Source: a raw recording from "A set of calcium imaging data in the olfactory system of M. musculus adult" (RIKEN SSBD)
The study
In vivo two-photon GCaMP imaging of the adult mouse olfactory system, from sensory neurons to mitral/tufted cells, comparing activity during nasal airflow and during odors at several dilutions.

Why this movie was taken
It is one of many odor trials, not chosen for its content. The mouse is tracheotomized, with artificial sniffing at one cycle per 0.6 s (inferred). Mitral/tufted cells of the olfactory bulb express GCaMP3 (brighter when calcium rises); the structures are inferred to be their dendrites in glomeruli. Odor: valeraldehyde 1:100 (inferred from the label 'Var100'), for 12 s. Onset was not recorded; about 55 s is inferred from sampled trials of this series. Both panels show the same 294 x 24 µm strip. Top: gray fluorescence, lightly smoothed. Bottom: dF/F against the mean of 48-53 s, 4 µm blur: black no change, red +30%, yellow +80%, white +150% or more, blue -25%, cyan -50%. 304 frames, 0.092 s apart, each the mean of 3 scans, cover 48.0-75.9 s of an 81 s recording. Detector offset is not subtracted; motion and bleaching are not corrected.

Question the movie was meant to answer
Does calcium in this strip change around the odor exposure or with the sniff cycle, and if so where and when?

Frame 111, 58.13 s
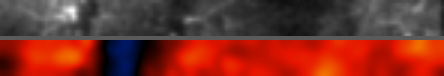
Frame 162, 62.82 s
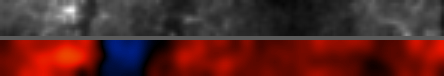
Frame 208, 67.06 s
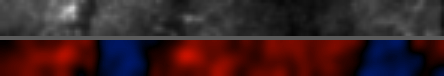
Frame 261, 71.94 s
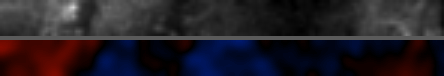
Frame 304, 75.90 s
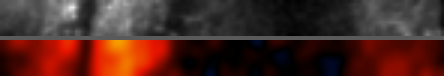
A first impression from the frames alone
Dendrites silent during odor later build up sniff-paced calcium over successive sniffs. Seen: after staying below its mean until about 70.8 s, the core's peaks grow from about 22% at 72.2 s to about 47% at 75.90 s. Its troughs also rise, so a sustained part builds beneath the pulses. It is still growing when the movie ends. Established: rebound after inhibition is usually fastest just after release. Inference: a start several seconds after odor end, followed by growth, fits slow recruitment better, such as recovering or facilitated sensory input, fading inhibition or a slow spontaneous state. The summary's repeat comparison (absent in the first, larger later) suggests that trial history matters.

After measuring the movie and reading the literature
A glomerulus reawakens sooner after later odor repeats
In one field of a mouse's smell center, a unit that answers an odor and then falls quiet comes back sniff by sniff after the odor ends, clearly in 3 of 4 repeats and sooner in later ones, for a reason not yet tested.

First, what could not be tested: there are no blank trials, odor-concentration record, sensory-axon or glutamate imaging, or inter-trial times. The cause is therefore open. File number is assumed to give repeat order.

Seen: in repeat 3 the glomerulus between the dark clefts gains sniff-locked activity from about 71 s until the excerpt ends. Peaks reach +47% and troughs rise. The core gains 31.0 units while the left, mid and right glomeruli change by -12.9, -0.4 and -9.7, and the clefts by -1.1 and +0.5. All sub-regions rise together.

It is clear in 3 of 4 repeats. In repeats 2, 3 and 4 the start is 72.6, 70.8 and 68.4 s at 3 SD, with the same order at 5 SD and at +10 units; at the lowest test repeats 2 and 3 tie. Repeat 1 fails both thresholds but shows a faint late rise of 3.0 units. The gain stops growing between repeats 3 and 4 (31.0 and 29.9). Signal-defined odor timing differs by under 0.4 s. Four repeats of one field, apparently one mouse, are few: three starts fall in order by chance 1 time in 6.

Two corrections. The core responds at odor onset before falling quiet. Its apparent drop below baseline in repeats 3-4 is mostly a risen baseline; the late-odor raw level is 47.6-50.5 in all four.

Could the processing have produced it? Averaging three scans, blur and lack of motion correction smooth or displace signal, but would not create a rise limited to one structure. The dF/F baseline does shift the apparent zero, which is why raw levels are used; detector offset and clipping make percentages approximate. Both panels share one source. The excerpt hides the first 48 s and 76-81 s, so similar episodes elsewhere, and the end of the growth, are unseen. GCaMP3 summation probably adds to the rising troughs.

Inferred: sensory input returning after adaptation or block, with carry-over between repeats, is my first choice. Raised post-odor modulation in the left glomerulus and growing pre-odor modulation in three glomeruli favour it. Faster return with repetition speaks against ordinary adaptation, and repeat 3 was drifting before odor. Inhibition, a weakening source or a slow state remain.

The nearest paper opened, PMC8059884, reports sniff-by-sniff facilitation and suppression of glutamate input during odor. What is left as new is growth after odor that starts sooner on later repeats. The source paper and the odor-afterimage paper could not be read, so this is a new case of a known kind.

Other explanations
1. Release from bulbar inhibition, sooner with repetition, about 20%. For: core at floor while neighbours are active. Against: slow, graded return; PMC8059884 found little evidence for lateral suppression. Not tested here.
2. Odor source weakening over repeats, so less block, about 13%. For: right peak falls 129 to 105. Against: left (177-183) and mid (104-108) peaks steady, though possibly saturated.
3. Slow spontaneous, airflow or neuromodulatory state, about 20%. For: baselines and modulation rise across repeats; repeat 3 drifts before odor; with 4 repeats an order of starts can arise by chance (1 in 24 if all four are ranked, 1 in 6 for the three clear ones). Against: core pre-odor changes over a similar span were +0.7, +0.1, -5.1, +1.3 against +3.0, +16.1, +31.0, +29.9 after; neighbours do not grow with it.
4. Motion, focus or display artefact, about 2%. Against: shift at most 0.6 um, change confined to one structure. The registration itself can be biased by activity changes.
5. GCaMP3 summation across 0.6 s sniffs (established knowledge) probably makes part of the rising troughs under any rival.

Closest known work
Nearest opened: PMC8059884 (passages read): glutamate onto M/T dendrites facilitates, adapts or is suppressed over successive sniffs, with matching calcium. Same: sniff-by-sniff growth, suppression. Differs: during odor, with patterns consistent over repeats. Left as new: growth after odor, starting sooner on later repeats.
- PMC4585128 (passages read): 30 s odor lowers later glomerular responses for up to 4 min. Differs: a decrease.
- PMC5951802 (passages read): M/T glomerular habituation during prolonged odor. Differs: no post-odor growth in the passages read.
- PMC3578271 (passages read): OFF responses in 2% of glomerular regions. Differs: transient at offset.
- PMC4219419 (passages read): occasional mitral off-responses, none in almost 1000 tufted cell-odor pairs.
- PMC6397952 (passages read): M/T cells responding to a fall in concentration within a sniff.
- PMC5890244 (passages read): first sniff only; not informative.
- PMC3761593 (odor afterimage): tried, not open; may cover post-odor persistence.
- PMC6666450 and PMC3098702: tried, not open.

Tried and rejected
- Motion or focus: shift at most 0.6 um.
- One bright sub-region: all four halves rise together.
- Stimulus timing differing between repeats: under 0.4 s.
- Spill-over from the left glomerulus or a general rise: left and right means fall.
- Deepening inhibition over repeats: mainly a baseline effect.
- A fixed delay: start ranges from 68.4-69.6 to 72.6 s.
- My own earlier claims, withdrawn: that repeat 1 lacks the return outright; that the advance is an even 2 s; that clefts never change (profile at the left cleft is -0.20, -0.12, -0.06, +0.05 against 66-70 s); that the gray panel is independent evidence.

